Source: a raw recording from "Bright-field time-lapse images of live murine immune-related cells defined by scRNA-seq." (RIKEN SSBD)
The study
The depositors filmed single live mouse cells, then isolated each with an automated cell picker and profiled it by single-cell RNA sequencing, which assigned its type. One set covers three cell lines (T cell, leukemia, hematopoietic progenitor); the other covers primary blood CD4+ T, CD8+ T and B cells.

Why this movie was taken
It is one of many single-cell recordings linking live appearance to a sequencing-defined type, and was not selected for any event. This cell was assigned to the T cell line; the three lines were apparently imaged as a mixture (inferred from the file name). Greyscale bright field, Nikon Ti2-E, 20x objective, one focal plane; there is no fluorescent marker, and brightness depends on optical contrast and focus. 30 frames, 1 min apart, 0 to 29 min. The 32 x 32 µm crop was enlarged 4x by interpolation (0.08 µm per pixel as shown; originally 0.32), with fixed contrast. It appears re-centred on the cell in each frame, so travel cannot be measured. Any other object's identity is unknown. No treatment or control is recorded; medium, temperature and substrate are unknown.

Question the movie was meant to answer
What do this cell's shape, outline and internal texture look like over 29 min, and do they change?

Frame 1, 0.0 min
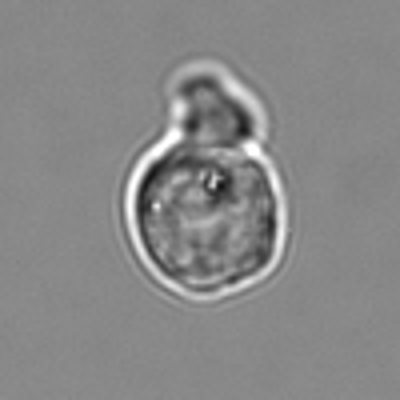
This is a single mouse cell, assigned by its RNA to a T cell line. It has a plasma membrane over a contractile actin-myosin cortex, and a nucleus that in T-lymphoblastic lines is typically large (PMC9268620), though it cannot be outlined here. Cortical tension pulls such a cell toward a sphere. Local actin assembly pushes out ruffles or a leading edge, cortical weakening lets blebs swell, and a polarised T cell can gather a rear uropod. Over 29 min, the recording asks how stable this balance and the internal organisation are.

At the start the main body is rounded, about 12 µm across, with a continuous, sharp edge that suggests an intact membrane. Its far side is slightly angular, so the cortex is not holding a perfect sphere. Its interior is mottled, probably nucleus and organelles overlapping in one focal plane, and a highly refractile cluster, possibly vesicles or lipid droplets, lies near the neck.

A lobe about 6–7 µm wide joins the body there. It could be the cell's own protrusion, either actin-driven or a uropod, which would mean the cell is polarised. The pale band across its base also allows an attached small cell or fragment. Whether it reshapes or withdraws into the body should help separate these.

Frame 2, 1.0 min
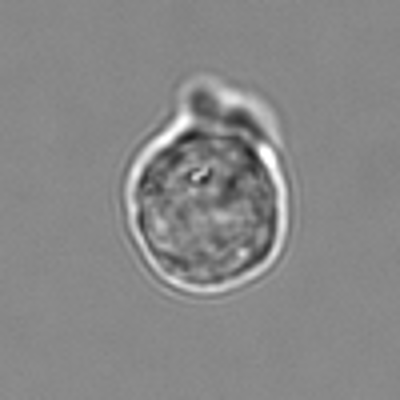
The cell is probably drawing its lobe back in and remodelling it. Within a minute the single broad lobe has dropped from roughly 6 µm tall to under 4 µm and split into a narrow knob and a low fold lying along the cell's shoulder. Change this fast fits actin turnover in a ruffle-like protrusion, with actin filaments disassembling in one part while others persist, and myosin possibly helping to pull it in. A stable uropod is now less likely. A soft attached cell or fragment remains possible, because a thin boundary still separates the lobe from the body. The lobe is also blurrier, so some of the apparent loss could be it tilting out of focus.

The main body has become rounder and its angular far side has smoothed, as expected if cortical tension is evening out. Its edge remains continuous. The refractile cluster persists and shifts slightly, while the surrounding mottling rearranges, from organelle movement, cell rotation or a focus change.

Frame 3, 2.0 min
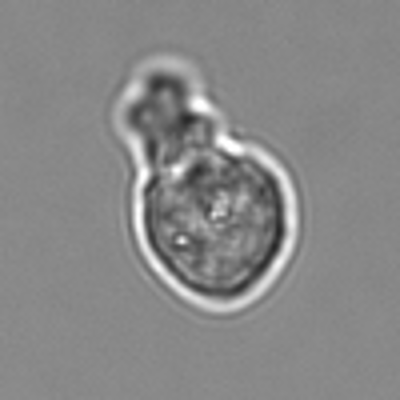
The cell is pushing its lobe out again, so the withdrawal I inferred at 1 min was at most brief and may have been partly tilt. The low knob and fold have given way to one thick protrusion about 7 µm long and 5 µm wide, leaning toward the opposite shoulder. Regrowth this fast fits actin assembly at the tip, perhaps helped by cortical contraction driving cytoplasm through a weak spot. Its lumpy, textured contents argue against a smooth, clear bleb.

The outline now runs almost unbroken from one flank into the lobe, favouring a protrusion of this cell. A broken pale boundary at the base still leaves an attached cell possible.

The body's far end has narrowed, making it egg-shaped along roughly the lobe's axis, as if the whole cortex is being reshaped. The refractile cluster now lies nearer the body's centre, and a second bright granule is in focus on one side; organelle movement, rotation or focus could explain both.

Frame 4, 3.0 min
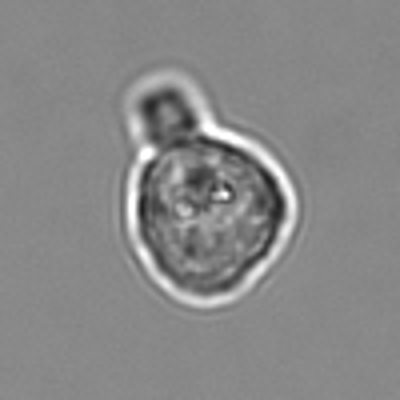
The cell is pulling its protrusion back in. The lobe has shortened from about 7 to 4 µm and become a stubby, narrower knob, while the body has lengthened by roughly 1 µm toward it. The material at the lobe's base has probably been absorbed into the body, as expected if actin there disassembles and cortical tension drives cytoplasm back. The pale boundary has gone from the base and the halo is open at the neck, which favours continuity. However, a dark body edge still runs partly across, so a small attached cell remains possible. The knob is blurred, so tilt may exaggerate its shortening.

The rest of the cortex is also active: one flank now bulges to a blunt corner with a shallow dent beside it, suggesting uneven tension or local protrusion rather than simple rounding.

The bright cluster has become more compact, and the second granule, now dimmer and broader, lies about 2 µm nearer the neck. Their unequal shifts suggest internal flow, but rotation or focus could contribute.

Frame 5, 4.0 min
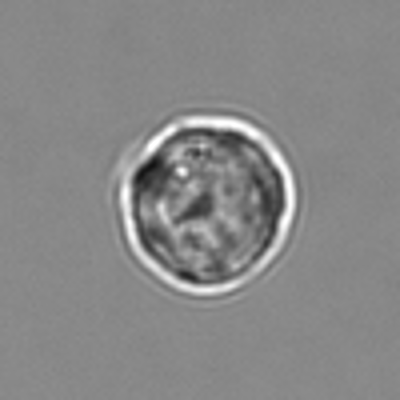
The cell has nearly finished losing its protrusion from view, and cortical tension has pulled its sharp outline back to a near-sphere about 12–13 µm across. The 4 µm knob is gone within a minute, but a faint, blurred band about 1 µm deep still lies outside the slightly flattened shoulder close to the old neck, with a dense patch just inside it. These may be the collapsing base, where actin is still being dismantled, or the remains of the lobe lying above or below the focal plane. The change favours a transient protrusion over a stable uropod or an attached cell, but the lobe could have tilted over the body, or a fragment could have detached and left the crop. Body size cannot decide: absorbing so small a lobe would widen the cell by only about 2%.

The blunt flank corner and its dent have also largely smoothed, so tension has evened out around the cortex.

Inside, a single compact granule now sits near the dense patch, and a dark wedge lies near the centre. I cannot match them to the earlier granules; rotation, internal flow or a focus change could explain the rearrangement.

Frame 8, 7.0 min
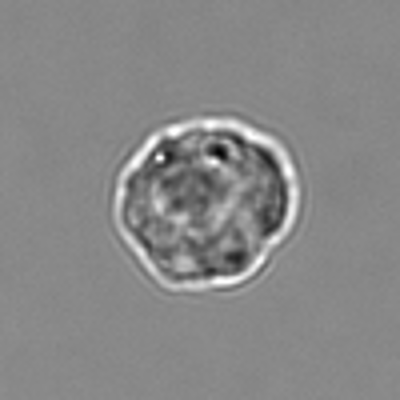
The cell has shifted its cortical activity away from the old protrusion site and is now deforming over much of its outline. The blurred band beside the old neck grew into a low bulge reaching roughly 1.5 µm outward at 5 min, probably a brief regrowth or an out-of-focus remnant tilting into view, and was gone by 6 min. The opposite flank then sharpened to a corner, flattened, and by 7 min had become two shallow bulges separated by a notch. Uneven actomyosin tension, with contraction at the notch and cytoplasm pushing out beside it, would explain this, though small ruffles could look similar. The body is about half a micrometre wider but slightly shorter, so reshaping fits better than swelling.

The dense patch under the shoulder has thinned, consistent with the collapsed base dispersing. Inside, the dark central wedge rounded into a spot and then lost definition, while two refractile granules now lie near the edge. Nuclear rotation, organelle movement or focus could explain these changes.

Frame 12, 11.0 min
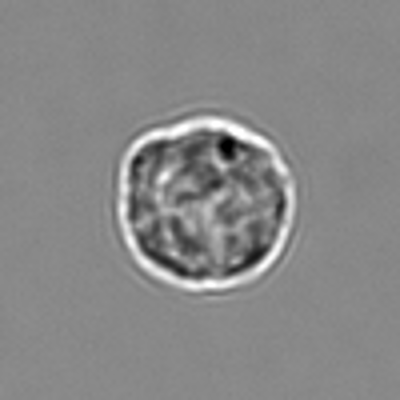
The cell is evening out one side of its cortex while deforming another, so its tension still fluctuates locally rather than settling into a lasting front and rear. The notch between the two bulges flattened into a straight facet by 8 min and had curved outward by 11 min, as expected if local actomyosin contraction relaxed. From 9 min the granule-bearing side rose into a low peak, which broadened into a shallow dome with a dent beside it. Weak actin-driven pushing or uneven tension could explain this. The body is about half a micrometre narrower and nearly round again, with no new lobe.

The larger granule stays under this active edge throughout, arguing against large rotation in the image plane. Its change from dark-and-bright to mostly dark suggests a shift in depth or focus; it may be a lipid droplet or lysosome. The smaller granule fades by 10 min and cannot be followed. Two dark patches inside a paler ring at 10 min could be nucleoli or dense chromatin, but they blur into streaks by 11 min, so focus or nuclear movement remains possible.

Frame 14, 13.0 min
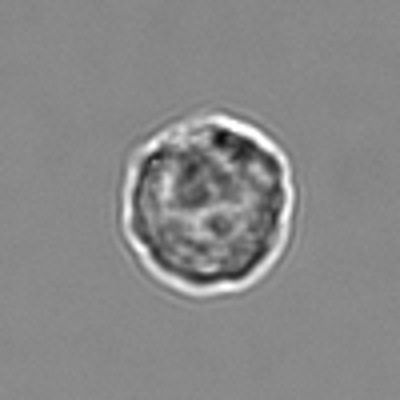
The cell is concentrating its activity on the granule-bearing side again, probably starting a small, thin protrusion there. At 12 min the shallow dome still had a thick, sharp edge. By 13 min the stretch beside the granule has filled out into a pale, lumpy cap about 3 µm wide with a faint border. A ruffle built by actin assembly, lying partly above or below focus, would explain this; a small bleb is possible, though its texture argues against a clear one. Membrane rupture is unlikely, since the rest of the edge is intact and the body has not collapsed.

The body has lengthened toward this side by about half a micrometre and narrowed by a similar amount, and its outline is more faceted, suggesting uneven cortical contraction rather than swelling.

The dark granule remains beside the cap, and a bright streak along the neighbouring flank persists, again arguing against large in-plane rotation. A dark spot in a pale ring near the centre at both 12 and 13 min could be a nucleolus or dense chromatin.

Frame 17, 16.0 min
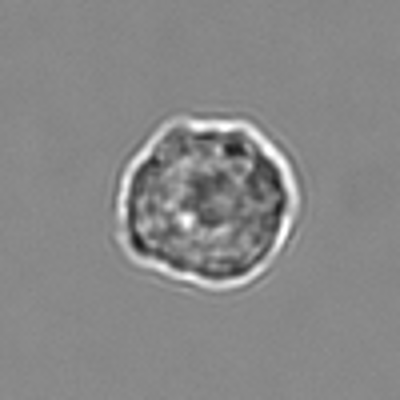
The cell has turned the faint cap beside the dark granule into a broad, low shoulder rather than a new lobe. By 14 min the cap had a sharp, continuous edge, further evidence against rupture. It stayed low at 15 min and by 16 min was a flat facet between two blunt corners. Cortical tension probably limited its outgrowth, with actin assembly or a weak cortex supplying the initial push, though part of the change could be the cap coming into focus.

The rest of the cortex deforms too: one flank is notched at 15 min but bows outward at 16 min, while the side opposite the cap flattens beside a new corner. The body is nearly 1 µm shorter toward the cap and wider by a similar amount, so reshaping again fits better than swelling.

The dark granule stays beneath the shoulder, and a bright granule, clear from 14 min, shifts only about 1–1.5 µm. Large in-plane rotation is therefore unlikely. The dark central patches become bands and then one diffuse area, from nuclear movement or focus.

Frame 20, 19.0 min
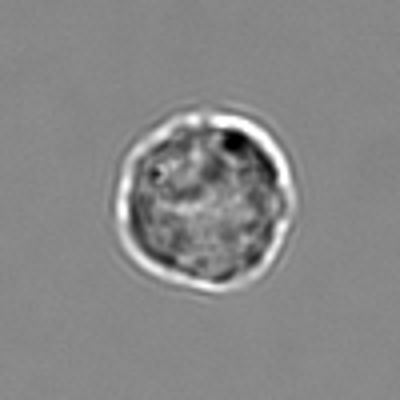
The cell has relaxed the flat facet on its granule-bearing side, again without building a lasting protrusion. The facet and its two corners persist at 17 min, then bow outward into a smooth arc by 18 min. Local actomyosin contraction has probably eased there, letting internal pressure round the cortex. The opposite side flattens at 17 min, bulges beside a dent at 18 min, and largely smooths by 19 min. The body ends about half a micrometre longer toward the old facet and nearly unchanged in width.

On the neighbouring flank, the edge weakens at 18 min and encloses a small pale bump, about 2 µm long, at 19 min. This may be a new ruffle or a very small bleb, though tilt could soften the edge.

The dark granule stays under the cortex and becomes darker and broader, more likely through focus than growth. The bright granule cannot be followed after 16 min. A central dark patch, compact at 17–18 min, becomes separate smudges by 19 min, through nuclear movement or focus.

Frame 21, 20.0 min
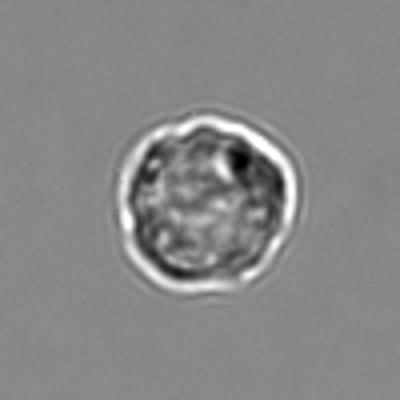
The cell is again moving its cortical activity to a new place, buckling the smooth arc that formed by 19 min without extending a lobe. A low peak with a dent on one side now rises beside the dark granule, where the edge was faint a minute earlier. The cortex over the granule has flattened, ending in a blunt corner. Local actomyosin contraction over the granule, with actin assembly or a weak cortex at the peak, would explain the pairing. Overall width and length barely change, so this is reshaping.

The pale flank bump has given way to a thick, continuous edge, so it was a brief ruffle or bleb, or a tilt effect; a lasting rupture is unlikely.

The dark granule has shifted about 1.5 µm, roughly half of it inward and the rest along the cortex, and gains a bright inner border. It may have been displaced as the cortex flattened, though a depth change probably contributes. The central smudges have become finer mottling, from organelle or nuclear movement, or focus.

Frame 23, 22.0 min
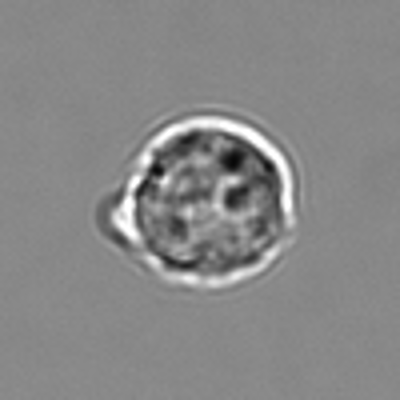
The cell has started a new, larger protrusion, its clearest since the first lobe withdrew. The flank opposite the edge gap described below was smooth and unbroken at 21 min. By 22 min it bears a bulge reaching about 2–3 µm beyond the body on a base about 5 µm wide. The bulge's smooth, dark rim lacks the lumpy texture of the first lobe, so cytoplasm pushed through a locally weakened cortex into a bleb is plausible. A thin, actin-driven lamella is equally possible, as is an out-of-focus lobe or attached fragment rotating into view. The body is about half a micrometre smaller across, consistent with material entering the bulge, though focus could also cause this.

Elsewhere, the peak beside the dark granule flattens by 21 min and becomes a smooth arc by 22 min, as local contraction probably relaxes. A short gap opens in the opposite edge at 21 min, then blurs into a faint corner, perhaps a tiny ruffle.

The dark granule stretches, then looks compact again. A second, smaller dark granule lies under the cortex at one end of the bulge's base; it was already there at 21 min, before the bulge showed. A dark spot in a pale ring appears nearer the centre, possibly a nucleolus or a vesicle coming into focus.

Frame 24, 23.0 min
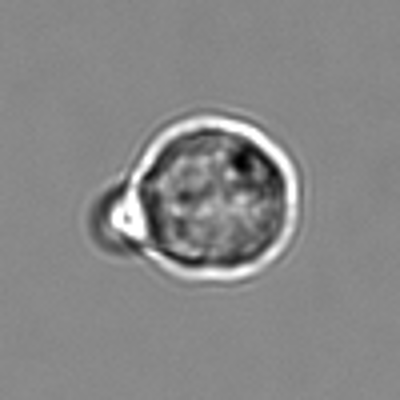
The cell is enlarging its new protrusion, which now reaches about 4 µm beyond the body, up from 2–3 µm, while its base has widened from about 5 to 6 µm. Its rounded outline and intensely bright core suggest a thick lobe bending light like a lens, making the thin lamella I thought equally likely at 22 min less so. Cytoplasm flowing through a weakened cortex would explain this growth, with actin assembly possibly contributing. The lobe's contrast is opposite to the body's, so it probably lies at a different height; its smooth rim may therefore be optical and is weak evidence for a bleb. Tilt could exaggerate the growth, and the dark body edge across the base still allows an attached cell or fragment.

The body's edge has flattened against the lobe, and the body is about half a micrometre shorter across the lobe's axis. The opposite edge gap has closed, so lasting rupture there is unlikely.

The dark granule stays near its cortex, but the ringed spot has disappeared, through organelle movement or focus.

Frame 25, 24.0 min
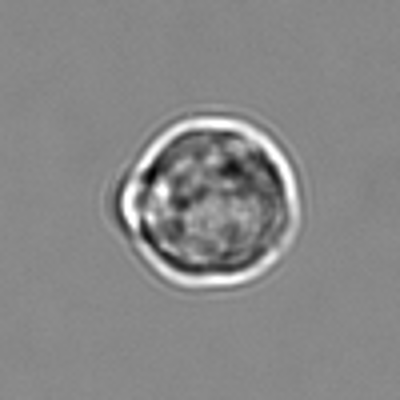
The cell is withdrawing its second protrusion, which has shrunk within a minute from about 4 µm to a low shoulder reaching roughly 1–1.5 µm beyond the body. The dark edge that crossed its base is now broken, and mottled cytoplasm runs into the shoulder, so an attached cell or fragment is less likely, although a lobe tilting out of view could exaggerate the loss. Actin and myosin reassembling under the membrane could pull a bleb back this way, and the speed of withdrawal is no obstacle: blebs in T cells depleted of Arp3 retract in about 30 s. Those blebs expand in only about 20 s (PMC7028084), however, whereas this lobe was still growing a minute after it appeared, so an actin-driven lobe remains possible.

The body is about 0.4 µm taller across the lobe's axis, consistent with returning cytoplasm, though focus could contribute. Two refractile spots lie in the shoulder. The dark patch at one end of its base sits where a small granule lay at 22 min, so it is probably that organelle, though folded cortex may add to it.

The opposite flank has a faint, blunt corner, and the dark granule lies about 1 µm farther inward and looks more diffuse, through movement or focus.

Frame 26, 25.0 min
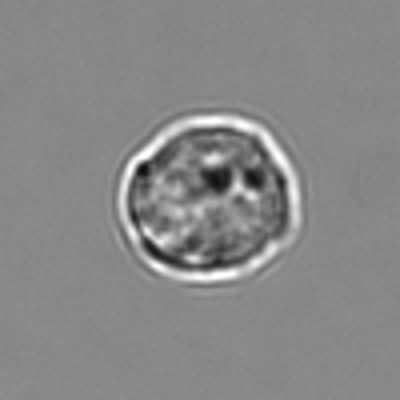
The cell has taken its second protrusion fully into its outline. The low shoulder no longer stands out as a separate bump. Its site is now a broad arc under one unbroken edge, and the dark line that partly crossed its base has gone. The cell's overall width is nearly unchanged, so the body seems to have widened into the shoulder rather than only pulling it inward. This is the best evidence so far that the second lobe belonged to this cell, as expected if a contractile cortex re-formed beneath its membrane. The dark patch under a corner at one end of the arc is probably the small granule that lay there before the lobe formed, rather than a fold left by its collapse.

Elsewhere, the granule-side cortex has flattened, and the blunt corner opposite the old lobe, still faint-edged, now has a dent beside it. It may be a small ruffle or bleb.

Two dark granules about 3 µm apart replace the single diffuse one. Either could be the original, so a second granule moving into focus is likelier than division.

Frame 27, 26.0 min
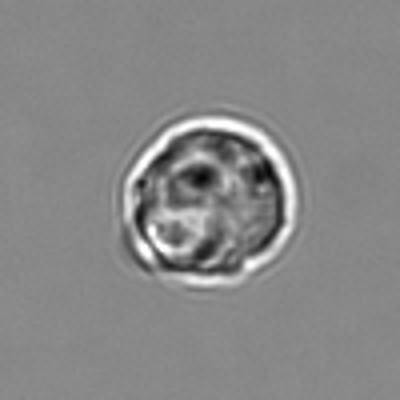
The cell is smoothing the flanks it was deforming a minute ago while its cortex becomes unsettled along a neighbouring stretch. The blunt corner opposite the old lobe and its dent are gone, and the flattened granule-side cortex bows outward again, so local contraction there has probably eased. The body is about 0.7 µm narrower along the old lobe's axis but no shorter across it, leaving it rounder.

Between the old lobe site and the vanished corner, the edge is now thin, stepped at both ends and nearly broken at one. A low ruffle or bleb starting there would explain this, although tilt could also split the edge. A pale area about 4–5 µm across, with a bright inner arc, has appeared beneath this stretch, perhaps vesicles or cytoplasm at another depth. Rupture is unlikely, as the body keeps its size and contents.

The small granule beside the old lobe's base looks smaller and lies about 1 µm along the cortex, from movement or focus. If they are the same pair, the two larger dark granules have separated from about 3 to 5 µm, one moving inward and one to the cortex. Whole-cell rotation in the image plane cannot explain that, though rolling could if they lie at different depths. The inner one, now within a paler surround, could instead be a nucleolus in focus.

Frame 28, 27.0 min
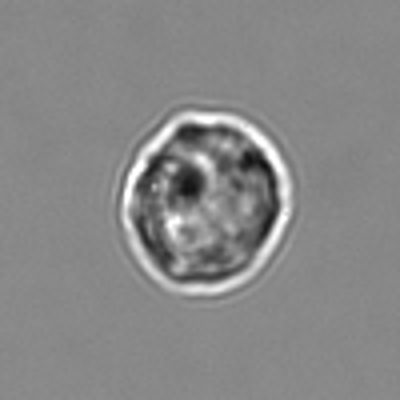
The cell has absorbed the unsettled stretch of cortex into a broad, rounded end instead of extending a separate lobe there. The thin, stepped edge is now thick and continuous, further evidence against rupture. A brief ruffle or bleb could have been pulled in as actin and myosin re-formed beneath it, but a tilted edge returning to focus would look similar.

The body is about 1 µm longer along the axis through that stretch, with almost unchanged width. Its sides have straightened into facets meeting at blunt corners, and one flank is slightly dented, as expected if cortical tension is pulling unevenly. The larger outline need not mean swelling, because the cell could have thinned in depth or turned.

The two dark granules are now about 5.5 µm apart, so their separation has slowed. Both also lie further round the cell in the same direction, the outer by about 10° and the inner by about 30°, which suggests that the contents, or the whole cell, are partly turning. The inner one is broader and rounder, which favours a change in depth or focus over growth; whether it is an organelle or a nucleolus is still unresolved.

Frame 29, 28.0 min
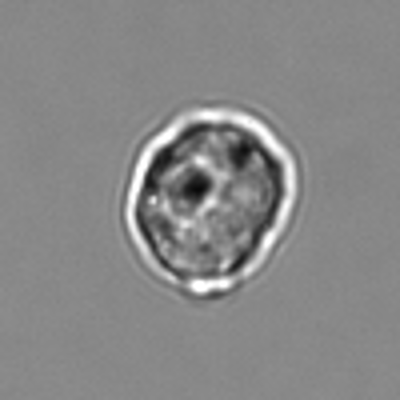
The cell is probably starting another small protrusion at the end farthest from the two dark granules, apparently the stretch it had just rounded off. The thick, continuous edge there has become a stepped, refractile cap about 3.5 µm wide, with a thin dark rim outside it. Local actin assembly in a ruffle, or cytoplasm entering a small bleb, would explain this. The cap barely extends the cell's outline, however, so a tilted or defocused edge remains possible. Its reversed contrast recalls the second lobe at 22–23 min, suggesting it also lies at a different height.

Elsewhere, the granule-side flank forms a blunt corner, with a shallow dent farther along toward the cap, while overall width is unchanged. Cortical tension is still shifting locally.

The outer granule has moved about 1 µm off the cortex, narrowing the pair's separation to about 4.5 µm. The inner one now lies in a pale-bordered, angular area 4–5 µm across, which could be a vacuole or part of the nucleus around a nucleolus; bright field cannot decide.

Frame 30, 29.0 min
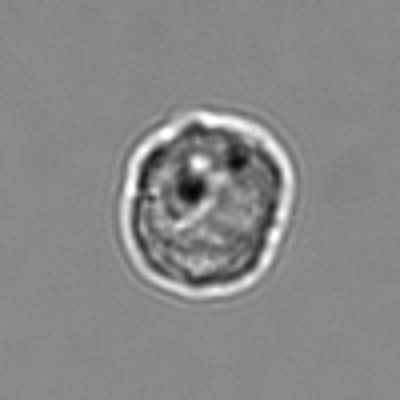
The cell has absorbed the faint cap into a broader, rounded end rather than extending a third lobe. Its edge there is again thick and continuous, and overall width and length barely change. A small ruffle or bleb may have been pulled in by cortical actomyosin, but a tilted edge returning to focus would look the same. The dented flank has largely smoothed, while the granule-side cortex now rises to a small peak beside a flattened stretch, so tension is still shifting locally.

The two dark granules stay about 4.5 µm apart. The pale border around the inner one has broken into a straight streak about 3.5 µm long and a bright spot, so its angular enclosure was not a stable outline; this weakens the vacuole idea, though focus could contribute.

Over 29 min, the cell made two prominent but transient lobes and repeatedly reshaped its cortex, without visible division, lasting rupture or a stable front and rear. Its membrane appears intact throughout, but bright field cannot identify the granules or confirm the actomyosin mechanism.

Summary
This cell, assigned by RNA to a T cell line, probably keeps its shape through a balance between actomyosin tension in the cortex, which rounds it, and local actin assembly or cortical weakening, which lets lobes out. At 0 min it carried a lobe 6–7 µm wide, which collapsed at 1 min, extended again at 2 min, shortened at 3 min and was largely gone by 4 min, apart from a blurred low bulge that was faint at 4 min, clearer at 5 min and gone by 6 min. From 6 to 21 min the roughly 12–13 µm body formed notches, facets, low caps and small peaks that came and went within a few minutes, without a lasting front or rear. A second lobe appeared on another flank at 22 min, reached about 4 µm at 23 min, shrank at 24 min and merged into the outline by 25 min. Small edge changes continued to 29 min. A dark granule stayed beneath one stretch of cortex from 7 to 23 min, a smaller one lay beside the second lobe's base before and after that lobe, and a further dark body was visible from 25 min. The cell did not visibly divide or rupture.

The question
The movie answers this partly. Shape and outline are answered clearly: the cell is a near-sphere with an almost always continuous edge, and it does change. Lobes show at 0–3 and 22–24 min, withdrawal at 4–6 and 24–25 min, and smaller cortical deformations at 7, 16, 20 and 29 min. Body size varies by only about 1 µm, which gives no clear sign of swelling. Internal texture is mottled, with granules that shift, fade and reappear, but one focal plane cannot separate real rearrangement from rotation or focus. The nucleus is never clearly outlined. Three other cells assigned to this line behave differently from one another: one stays almost round, one shows only low corners and caps, and one repeatedly extends much longer lobes and pulls them back within minutes. Transient lobes therefore occur elsewhere in the line, but are not a constant feature of it.

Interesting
1. The two lobes arose at apparently different sites about 20 min apart, and both were transient. This could mean recurrent protrusion without stable polarity. I am fairly sure of the changes, less of the mechanism: tilt may exaggerate their speed, and rolling could have moved a protrusion in or out of view. The second lobe grew for at least a minute, slower than the roughly 20 s expansion of blebs in Arp3-depleted T cells (PMC7028084), so an actin-driven lobe is a real alternative to a bleb. Filming labelled actin and membrane every few seconds in several planes, with Arp2/3 or myosin inhibitors, would separate them.

2. Two dark granules separated from about 3 to 5 µm between 25 and 26 min, if they are the same pair. In-plane rotation cannot explain that, but rolling could if they lie at different depths, as could organelle transport or nuclear movement. Confidence is moderate to low. Lysosome, lipid-droplet and DNA dyes with z-stacks would identify them.

3. Some small caps and peaks formed near the dark granule (9, 13 and 20 min), but between 6 and 21 min the outline moved about equally in every direction, roughly 0.15–0.18 µm per minute, so the granule does not clearly mark an active cortical region. What sets how active a whole cell is may be more informative, since cells of this line differ so much. Comparing shape change with each cell's RNA profile, including cell-cycle and cytoskeletal genes, would test it.

